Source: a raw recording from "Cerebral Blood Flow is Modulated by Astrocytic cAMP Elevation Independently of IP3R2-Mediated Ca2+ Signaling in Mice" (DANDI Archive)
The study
The authors ask whether raising cAMP in astrocytes, which wrap the brain's blood vessels, changes vessel diameter, and whether calcium release through the IP3 receptor type 2 (IP3R2) is needed. bPAC, a bacterial enzyme that makes cAMP under blue light, was expressed in mouse cortical astrocytes by AAV.

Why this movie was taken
It is one of many recordings comparing IP3R2 knockout and wild-type mice. This is an awake female knockout, about 16 weeks old; somatosensory cortex is seen from above with a one-photon macroscope. Albumin-mScarlet labels blood plasma, so surface vessels are bright; astrocytes, cAMP and calcium are not shown. Left: fluorescence. Right: smoothed change from the first 14 s (mid-grey none, white brighter, black dimmer, ±5%). Bright lines along both walls of a vessel mean widening, dark lines narrowing; one bright and one dark wall means movement. Blue light is on from 14.2 to 15.2 s; dimming of all vessels then is light leak. The clip is an excerpt (0 to 89.4 s), 0.6 s per frame, each averaging three raw frames. Small sideways shifts and broad brightness changes were corrected. Scale not recorded.

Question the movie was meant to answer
Does vessel diameter change after the light pulse in a mouse lacking IP3R2, and if so which vessels, in what direction and when?

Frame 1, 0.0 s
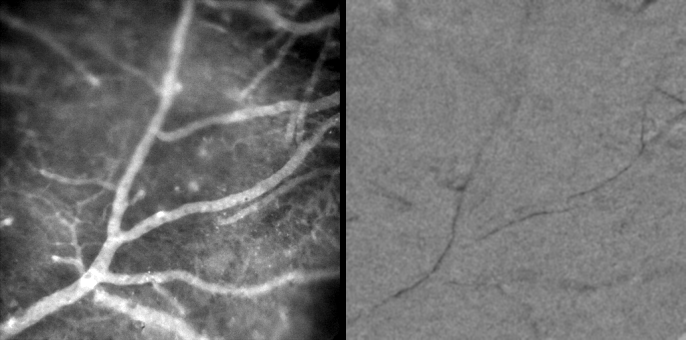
The surface vessels of the somatosensory cortex set how much blood reaches the tissue below, and they are at rest here, before the light pulse. Pial arteries carry a ring of smooth muscle that contracts or relaxes to set resistance, whereas veins have sparse contractile cells and change more passively. Albumin-mScarlet fills the plasma and outlines a large trunk joined by several long branches, plus finer side vessels. It marks the lumen only, so it cannot by itself distinguish artery from vein.

Unseen astrocytes wrap vessels within the cortex with their endfeet and can release vasoactive signals. Blue light will drive bPAC to make cAMP in these cells. Because IP3R2 supplies most calcium release from their internal stores, the knockout tests whether cAMP can change vessel calibre without that route.

Relative to the 14 s baseline, most of the tissue is unchanged. Thin dark lines follow mainly single edges of the trunk and the middle branch, without consistent partners on the opposite walls. These vessels therefore sit slightly off their average position or are marginally narrower on one side. In an awake mouse, small brain movements or spontaneous vasomotion probably explain this; any later response must exceed it.

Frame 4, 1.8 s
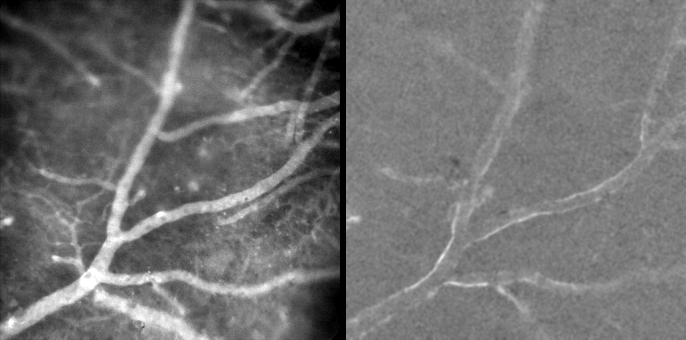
The vessels expand slightly on their own, well before the light pulse, so cAMP made by bPAC cannot be the cause. The dark edges seen at the start fade by 0.6 s; bright ones appear by 1.2 s and strengthen by 1.8 s along the lower trunk, the middle branch and the lower branch. Many are still one-sided, but the opposite walls do not darken, and parts of the middle and lower branches brighten along both walls. That favours slight widening over pure sideways movement.

The lumen of the trunk and some side vessels also brightens faintly, suggesting a little more labelled plasma there, although a small change in focus could do the same. In awake mice, spontaneous vasomotion, arousal or body movement can relax arterial smooth muscle and alter venous filling within seconds; one of these is probably at work. This swing without stimulation raises the bar for attributing a later change to astrocyte cAMP.

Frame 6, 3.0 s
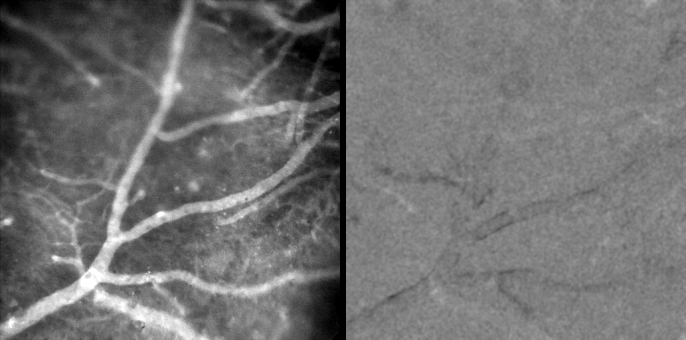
The brief widening reverses: within 1.2 s the tree goes from about 4% above its average calibre to about 1% below it. The bright edges weaken but persist at 2.4 s, then give way within one frame to faint dark lines. The middle branch near the trunk darkens along both walls, while the lower trunk darkens mainly on one; the lower branch, its offshoot and the fine side vessel left of the trunk narrow too.

The branch that meets the trunk higher up and the wide vessel at the bottom stay within about 0.5% of their average. That selectivity points to a real calibre change in one set of vessels, because venous filling or a focus shift should reach the quiet vessels as well. Vasomotion in arterial smooth muscle is a good candidate: in awake mouse cortex such oscillations (0.05 to 0.25 Hz) are strongest in arterial walls and weakest in veins [PMC12361817]. A pressure change stretching the arteries could add to it. A dark patch opposite the middle branch's bright edge at 2.4 s shows that some movement is mixed in. The light pulse has not yet come, so this is baseline fluctuation.

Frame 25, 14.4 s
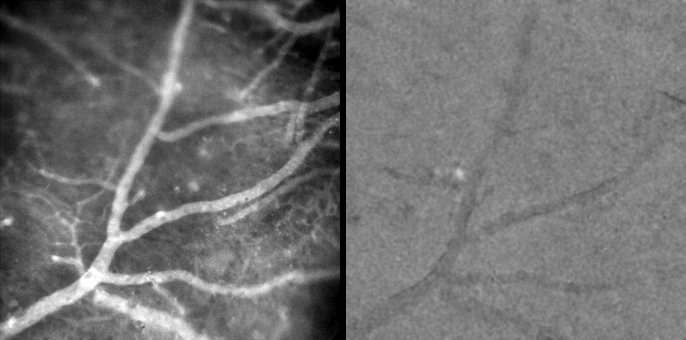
Blue light has just come on, so bPAC in the astrocytes should be starting to turn ATP into cAMP, though no vessel response is identifiable yet. The trunk and main branches dim across their whole lumen rather than along paired walls. That is the light leak, not loss of plasma or constriction, and it may hide small calibre changes.

Before the pulse, the connected tree kept swinging between slight widening and slight narrowing every 2.5 to 4 s. It reached about 2% above average at 6.0 s and 1.5% at 11.4 s, and fell about 2% below at 3.6 and 10.2 s. The 12.6 s narrowing was slight and had almost gone by 14.4 s. At 8.4 s the middle branch also shifted, one bright wall facing a faintly dark one. The upper branch and wide bottom vessel did not follow, so arterial vasomotion or pressure changes probably drive the rhythm. It sets the bar for any later response at about 4%.

A compact bright spot among the fine vessels just left of the trunk grows from about 12 s, before the light, so astrocyte cAMP did not start it.

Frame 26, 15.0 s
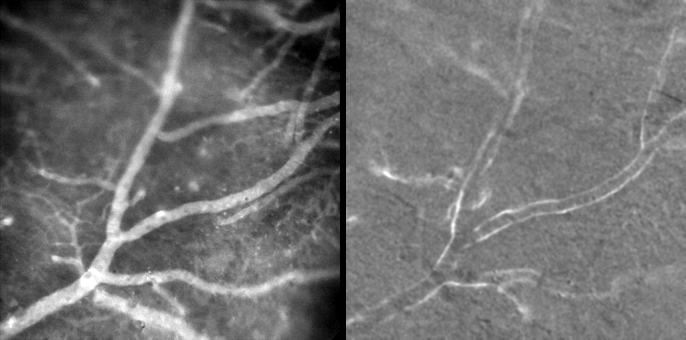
The connected tree widens abruptly during the light pulse, by about 5% on average within one frame, more than any earlier swing. The middle branch leads with about 7%, bright along both walls over most of its length. The trunk and lower branch follow more unevenly, and the fine side vessel left of the trunk widens too. The upper branch gains only about 1% and the wide vessel at the bottom does not change, so a uniform focus shift or general venous filling is unlikely.

The direction fits dilation, but the speed leaves little time for astrocyte cAMP. The light began only about 0.8 s ago. bPAC can raise cAMP within about a second (in neurons, cAMP-gated currents peaked 1.2 s after a brief flash [PMC8522238]), yet the astrocytes must still signal to the wall and smooth muscle must relax. The tissue between the vessels takes on a fine relief texture that was absent before, so the brain has probably shifted; a startle or body movement with arousal is a good rival cause. Whether the widening lasts will help separate these.

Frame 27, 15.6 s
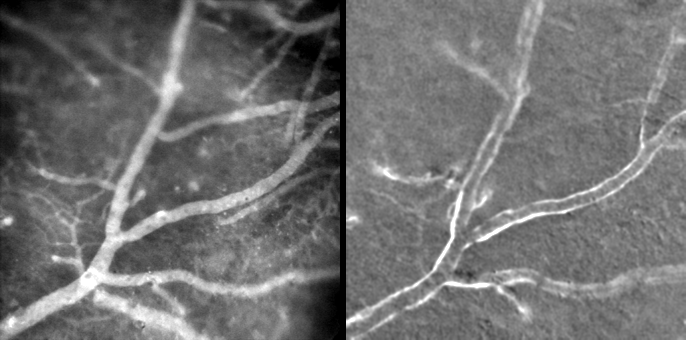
The dilation grows and spreads along one connected set of vessels, continuing after the light goes off at 15.2 s. The tree is now 10 to 16% wider than before, over three times its largest earlier swing. The trunk brightens along both walls for most of its length, the lower branch carries the widening outward, and the middle branch's lower wall strengthens most. Dark patches opposite the bright wall at the lower branch's base show that some movement is mixed in.

The upper branch widens by less than 3%, and the wide bottom vessel shows no clear change. The responding tree is therefore probably arterial, with smooth muscle relaxing and pressure stretching the wall.

The trigger remains open. The speed is not unusual for arteries: in awake mice, pial arteries reached their widest 1.3 to 2 s after a brief whisker stimulus began [PMC7481125], and this is 1.4 s after the light began. Sensory or arousal signalling could do it, and in mice without any opsin blue light alone dilated surface arterioles but not veins [PMC5290324]. Astrocyte cAMP could be joining in, but this onset is early for it. Whatever the trigger, this early dilation occurs without IP3R2.

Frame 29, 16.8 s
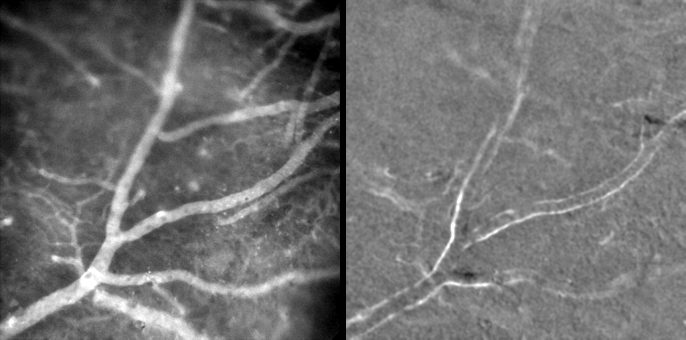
The first dilation peaks and then recedes quickly: the tree holds about 13% of extra width through 16.2 s and has lost half of it by 16.8 s. It is still 4 to 8% wider than before the light, including the upper trunk and outer lower branch, whose wall lines have become faint. The fine side vessel left of the trunk is already back to its resting calibre. The bright walls are now uneven, so some displacement lies on top of the remaining widening.

The large vessels' edges stay nearly as sharp as before, so defocus does not explain the widening. The halving within 0.6 s probably reflects a short-lived stimulus, with elastic recoil, falling pressure and returning muscle tone together. It fits poorly with cAMP alone: in neurons, cAMP-gated currents took about 10 s to halve after a bPAC flash [PMC8522238].

Two quieter vessels behave differently. The upper branch keeps about 2% of extra width while the tree falls, as a vein receiving more blood might. A faint kinked vessel between it and the middle branch brightens for the first time at 16.8 s, perhaps because more plasma has entered it, though slight refocusing could do the same.

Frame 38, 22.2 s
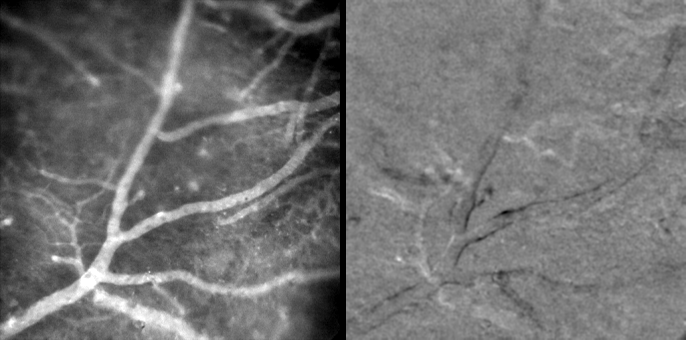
The large vessels keep some of the early dilation for a few seconds, lose it, widen once more and then narrow. The tree is still about 3% wide at 17.4 to 18.6 s and near its resting calibre at 19.2 to 19.8 s. A second widening reaches about 4.5% at 21.0 s, then flips to about 2% below rest at 22.2 s, with dark lines along both walls of the middle branch near the trunk and of the lower trunk. Around 19.8 s the tissue texture changes sharply and trunk walls become bright on one side and dark on the other, so the brain also moved. Both flips fit the tree's own rhythm riding on a decaying response.

The upper branch does something slower. It stays 2 to 2.7% wider from 15.6 to 21.6 s, far above its pre-light scatter of 0.4%, while the tree swings beneath it. If it is a vein, extra arterial inflow has probably distended it passively.

The kinked vessel and the fine vessels left of the trunk also stay bright through the flips, so they probably hold more plasma. About 7 s after the light, when cAMP could plausibly act, the large vessels show no sustained dilation.

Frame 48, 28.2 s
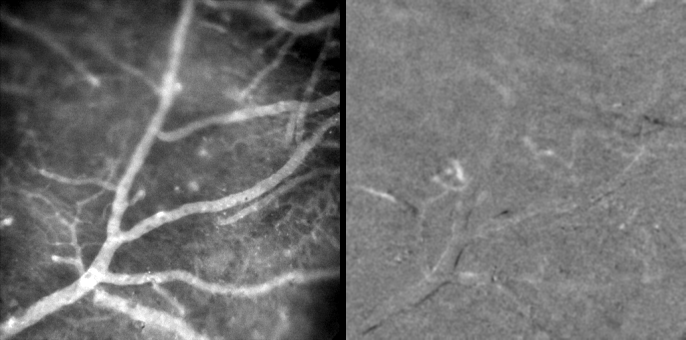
The connected tree undershoots its resting calibre for several seconds, then returns close to it. It is 2 to 4% narrow from 22.8 to 25.2 s, deepest at 24.6 s, when every large segment narrows and the lower trunk and middle branch are dark along both walls. The narrowing nearly lifts at 26.4 s, returns at 27.0 s and has mostly cleared by 28.2 s. One-sided dark lines in places show that displacement is mixed in.

This narrowing is about twice as deep as the pre-light troughs and lasts longer, so a rebound in arterial tone after the dilation, with vasomotion riding on it, is plausible. The upper branch's slight widening fades over the same seconds, from about 2% to 0.5%, as a vein would if extra inflow had ended. Neither change is the lasting dilation that astrocyte cAMP might be expected to cause.

The fine vessels left of the trunk and the kinked one stay bright regardless. Near the trunk, the spot that was already growing before the light becomes a compact patch, while a neighbouring fine vessel brightens in one stretch and darkens in the next. Red cells and plasma are probably redistributing between these small segments, though refocusing could contribute.

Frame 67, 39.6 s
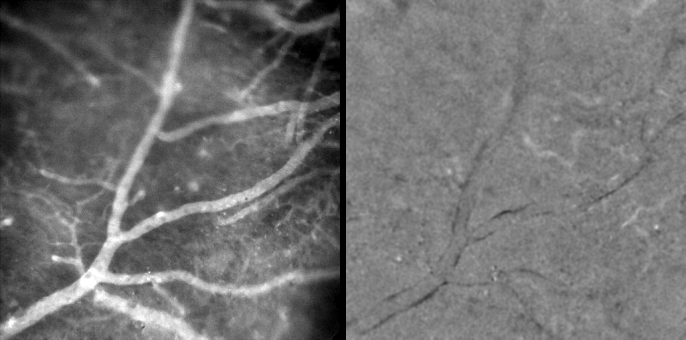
The undershoot returns once more and then ends, leaving the tree fluctuating around its resting calibre about 25 s after the light. The large vessels narrow again to about 3.4% below rest at 29.4 s, and most recover by 31 s. The lower trunk lags, staying about 2.5% narrow until 33 s. From then on the tree drifts within about 1% of rest until a slight widening at 37.8 s (about 2%) and a narrowing at 39.0 s (about 2.5%). At 33.6 s the middle branch is also displaced, one bright wall facing a dark one.

Narrowing therefore dominated from 22.2 to about 30 s, longer than any pre-light trough. A rebound in arterial tone remains the best reading of that stretch, whereas the swings at 37.8 and 39.0 s are the size of the spontaneous ones.

The fine vessels change on their own schedule. The neighbour's dark stretch deepens until about 33 s and has cleared by 35 s, and the bright patch by the trunk falls over the same seconds. A small segment whose red cells move on, letting plasma back in, could do this. The kinked vessel stays bright.

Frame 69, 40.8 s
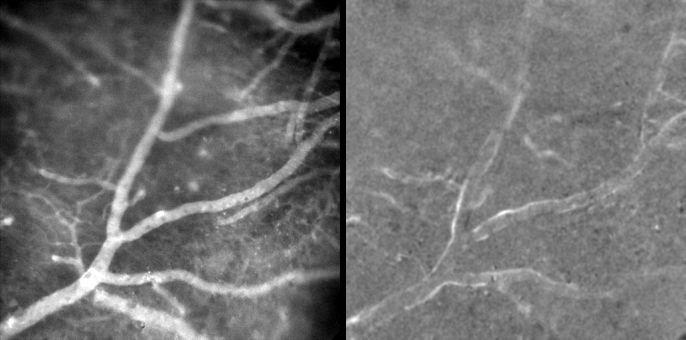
The connected tree swings from slightly narrowed to widened within 1.2 s, about 26 s after the light pulse. The dark paired walls are nearly gone at 40.2 s; by 40.8 s the middle branch and the inner part of the lower branch are bright along both walls, as are stretches of the trunk above the middle branch. Between the two junctions the trunk brightens mainly on one wall, so displacement is mixed in. The fine side vessel left of the trunk widens too.

The upper branch and wide bottom vessel again barely respond, so the same probably arterial tree is acting. The size is different, however: the tree gains about 4% here, as it did before the light at 1.8 s, against about 13% at its peak after the pulse. This is therefore an ordinary spontaneous swing, probably vasomotion or a brief pressure change, rather than a repeat of the post-light dilation. It shows that the tree needs no light to widen, but not that the larger event was spontaneous. A delayed cAMP effect cannot be excluded, but nothing here requires one.

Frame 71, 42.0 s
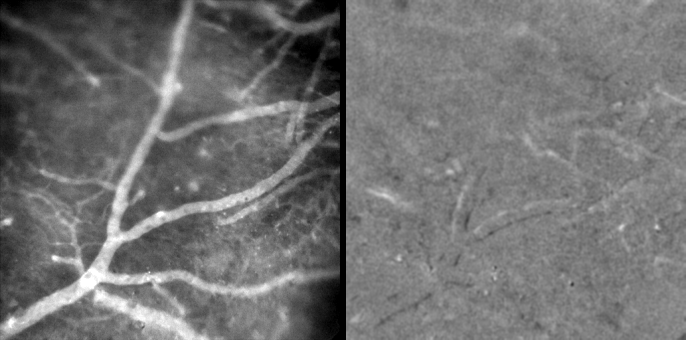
The second widening does not persist: the connected tree loses most of it within 0.6 s and is back at its resting calibre by 42.0 s. At 41.4 s the lower branch and the trunk below the middle branch have almost lost their bright walls. What remains is mainly displacement, with the trunk beside the middle branch and the middle branch itself each showing one bright wall facing a dark one. The lowest trunk has only a broken dark line, too little to call constriction.

Rise and fall both stay within the connected tree while the upper branch and bottom vessel hold steady, so defocus or venous filling is unlikely. A quick vasomotor swing, or a brief pressure change that stretched the arteries and passed, fits better. Lasting astrocyte cAMP fits poorly.

The fine vessels act separately. The side vessel that brightened with the tree fades, while a neighbour below it brightens into a compact patch and the kinked vessel stays bright. Local plasma and red-cell redistribution could do this, though refocusing remains possible at this scale.

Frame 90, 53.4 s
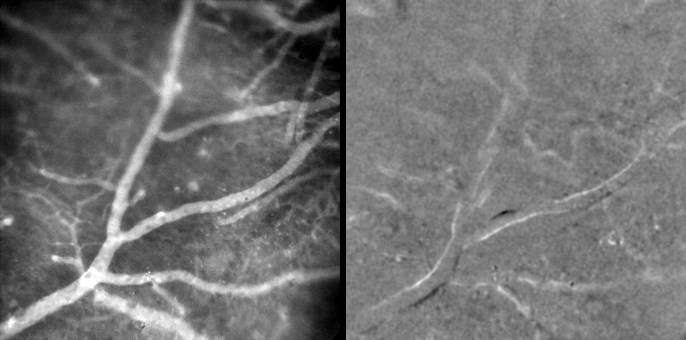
The connected tree keeps up its small calibre swings over these 11 s while also shifting sideways, and a sustained dilation still does not appear. It is about 2% narrow at 43.2 s, 2% wide at 46.2 s, 2% narrow at 47.4 and 49.2 to 49.8 s, and 1.6% wide at 51.0 s. These are the size of the pre-light swings, and the upper branch and bottom vessel do not follow them, so vasomotion in arterial walls, or pressure acting on them, probably continues.

The displacement runs on top. At 43.8 s the middle branch has a bright upper wall facing a dark lower one, and by 45.6 s the adjoining trunk looks displaced too; both fade by 48.0 s. From 51.0 s the middle branch brightens along its lower wall instead, reversing the shift. By 53.4 s the lower trunk has moved toward its upper left wall, opposite to the middle branch, so the vessels are bending or the tissue deforming locally rather than the whole brain shifting.

At 53.4 s the tree is again 1 to 3% wide in most parts. Some 38 s after the light, with similar swings before it, this is weak evidence for astrocyte cAMP.

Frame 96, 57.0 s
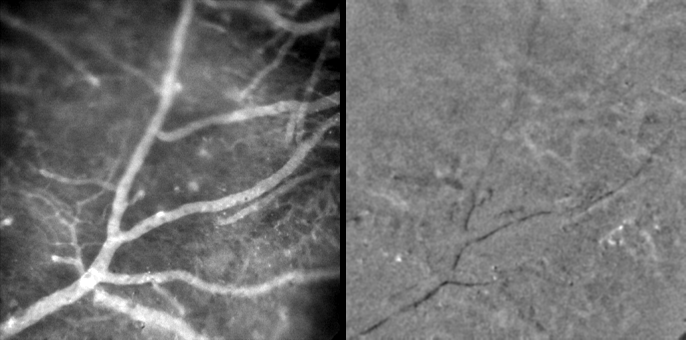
The connected tree widens briefly, then swings to slight narrowing, again without holding either state. At 54.0 s it reaches about 4% above rest: the dark partners seen at 53.4 s disappear, while both walls of the upper trunk and outer middle branch brighten, as do the lower branch base, its offshoot and the fine side vessel left of the trunk. The 53.4 s pattern was therefore probably the start of a widening mixed with displacement, more than the local deformation I emphasised.

This is gone by 55.2 s. A weaker widening of about 2% returns at 55.8 to 56.4 s, brightest on the trunk's left wall, before the tree flips within one frame to about 2% narrow. At 57.0 s dark lines follow mostly the lower or right walls without bright partners, fitting slight narrowing combined with a shift. The side vessel narrows too, while its lower neighbour and the kinked vessel stay bright.

The upper branch and wide bottom vessel stay out of it, so arterial vasomotion or pressure acting on the arteries is likelier than venous filling. Nothing holds long enough to suggest lasting cAMP action, about 42 s after the light.

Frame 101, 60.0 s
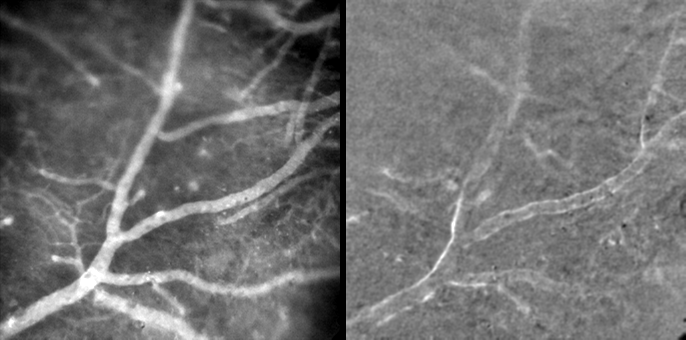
The connected tree passes from slight narrowing into its largest widening since the light, about 45 s after it. The narrowing is slightly deeper than at 57.0 s, since by 57.6 s the lower trunk darkens along both walls; it fades by 58.8 s. The reversal starts faintly at 59.4 s and is strong by 60.0 s, when the tree is 3 to 7% wide. The middle branch brightens along both walls for most of its length, as do the upper trunk and parts of the lower trunk. Between the two junctions the trunk brightens almost only on its left wall, so displacement is mixed in there.

Fine vessels join too, including side vessels left of the trunk and a thin one beyond the upper branch. The upper branch and wide bottom vessel again barely change, so the same tree is acting as at 15.6 and 40.8 s. Recurring arousal or movement, with arterial relaxation or raised pressure, is probably the cause. Delayed cAMP action is possible but needs persistence to support it.

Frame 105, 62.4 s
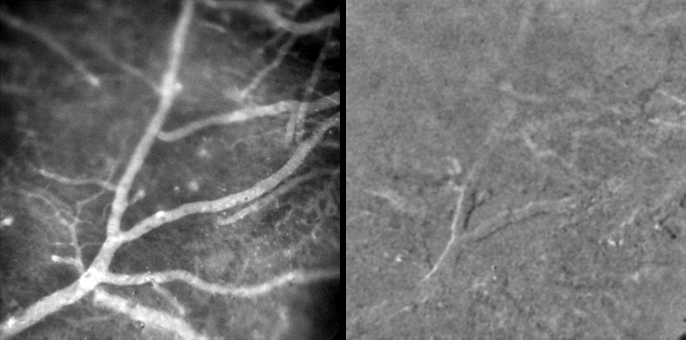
The connected tree reaches 5 to 9% above rest at 60.6 s, then relaxes to resting calibre over about 1.8 s, so this event also lacks the persistence expected of lasting cAMP action. It is the largest widening since the seconds after the light, at about half that size. Both walls brighten along the middle branch, especially its outer lower wall, and the upper trunk, lower trunk and lower branch strengthen too. The tree loses half of the gain in 0.6 s and the rest more slowly, much as at 16.8 s. The similar shape suggests a brief arterial dilation that ends with its stimulus.

Tissue movement accompanies it. The texture between the vessels changes sharply at 60.6 and 61.2 s, as it did around the light and not at 40.8 s, and between the junctions the trunk keeps a bright left wall with a dark stretch opposite. A body movement with arousal is therefore a likely driver, since locomotion and arousal dilate cortical arteries in awake mice. The kinked vessel is slightly dimmer at the peak and recovers afterwards, which could be a small tilt with that movement.

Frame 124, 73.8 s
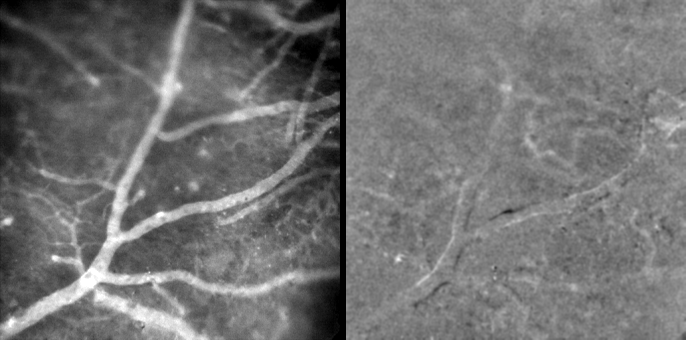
The connected tree rebounds into narrowing and then keeps alternating, and by 73.8 s it is mainly displaced, almost a minute after the light. At 63.0 to 63.6 s it is about 3% narrow, with dark lines along the middle branch, trunk and lower branch; these fade through 64.2 s. It then widens by about 3% at 66.6 s, narrows by 2.6% at 68.4 s and widens by 2% at 72.0 s, with smaller beats between. The narrowing just after the 60.6 s widening recalls the undershoot after the light, so arterial tone may overshoot whenever a dilation ends. The other swings resemble the pre-light ones and need no astrocyte cAMP.

At 73.8 s the middle branch has a bright lower wall near the trunk but a bright upper wall farther out, each facing dark stretches, and its calibre is near rest. The vessel has probably bent or tilted slightly rather than dilated.

Two bright spots among the fine vessels below the middle branch persist to 70.2 s, then vanish by 72.0 s. A red-cell-poor, plasma-filled capillary segment regaining red cells could explain this, though refocusing could too. The kinked vessel stays bright.

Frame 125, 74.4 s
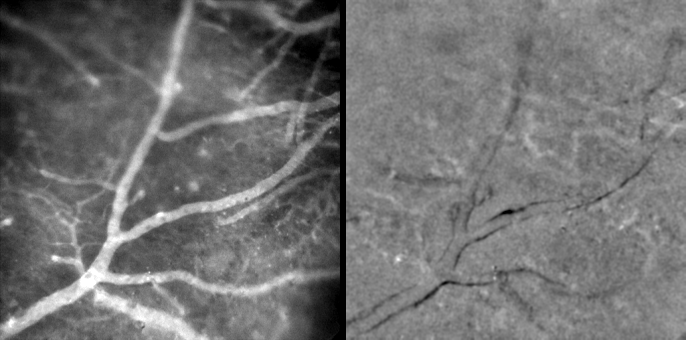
The connected tree narrows abruptly, from near its resting calibre to about 4% below it within 0.6 s, as deeply as in the undershoot near 24.6 s. The lower trunk, the trunk above the middle branch and the inner middle branch now darken along both walls, and the bright left wall of the trunk seen at 73.8 s is gone. The lower branch darkens mainly on its lower wall near the trunk and on its upper wall farther out, and the outer middle branch also darkens unevenly, so bending or displacement is mixed in.

The side vessel left of the trunk and the lower branch's offshoot narrow too, while the upper branch and wide bottom vessel barely change and the kinked vessel stays bright. The tree that widened earlier is therefore the one that narrows now, which points to the arterial wall rather than to focus or to venous filling. Smooth muscle contracting and a drop in arterial pressure are both possible, and the drop is steeper than vasomotion usually is; persistence would favour the muscle. About a minute after the light, this offers no support for lasting dilation by astrocyte cAMP.

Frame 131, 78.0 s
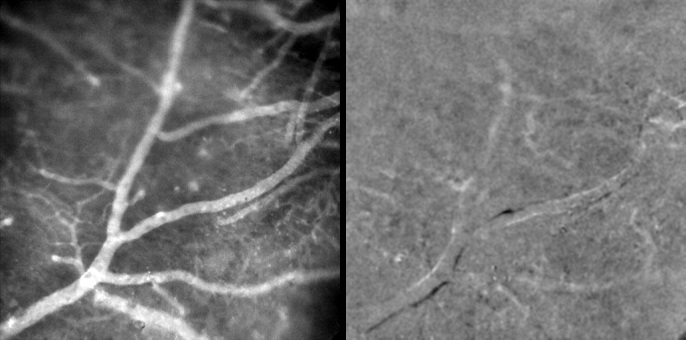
The narrowing does not last: the connected tree swings in and out of it twice within 3.6 s. It is about 4% narrow at 74.4 and 75.0 s, near rest by 76.2 s, 3% narrow again at 76.8 s, and back near rest by 78.0 s, when the upper trunk and outer middle branch are slightly wide. A spacing of 2.4 s is common in this tree, both before the light and after it. It is somewhat faster than the 0.05 to 0.25 Hz described for vasomotion in awake mouse cortex [PMC12361817], so pressure pulses may add to the muscle's rhythm. Breathing is a weaker explanation, since the upper branch and bottom vessel do not share the beat, and arteries and veins looked alike at the roughly 1 Hz attributed mainly to noise and breathing in that work.

A steadier component lies beneath the swings. The lower trunk's lower right wall stays dark, facing a bright upper left wall whenever the narrowing lifts, so the trunk is displaced as well as 1 to 2% narrow. A compact dark patch on the middle branch's upper wall near the trunk also persists, suggesting a local bend or tilt. Neither supports sustained dilation by astrocyte cAMP, over a minute after the light.

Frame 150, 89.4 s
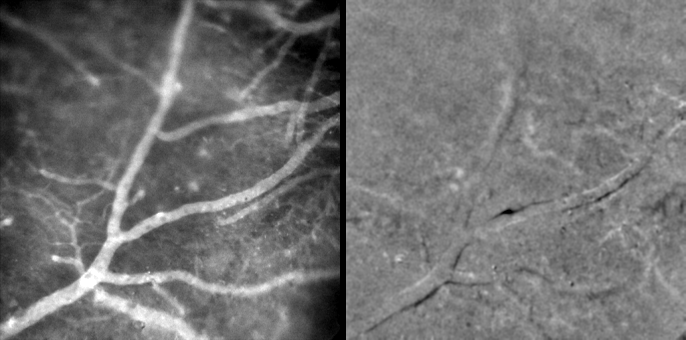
The connected tree ends slightly narrowed and displaced, about 75 s after the light, after several more swings in both directions. It is 1 to 2% wide at 78.6, 81.6 and 84.0 s, with the trunk's left wall and middle branch bright, and 1 to 2% narrow at 80.4 and 82.8 s between them. At 86.4 to 87.0 s it narrows to about 4% below rest, with paired dark walls on the lower trunk and inner middle branch, and it is still about 2% narrow at 89.4 s.

The lower trunk's dark wall and the middle branch's dark patch both weaken and return, so they were not the steady component I described at 78.0 s. The kinked vessel fades gradually to its pre-light level by 81.6 s while the tree swings both ways, then brightens again within a frame. A capillary briefly refilling with red cells could do this; tilt remains possible.

The large vessels therefore show no sustained dilation after the pulse. Because astrocyte cAMP is unseen and these swings could mask small effects, this recording alone cannot show that IP3R2 is required.

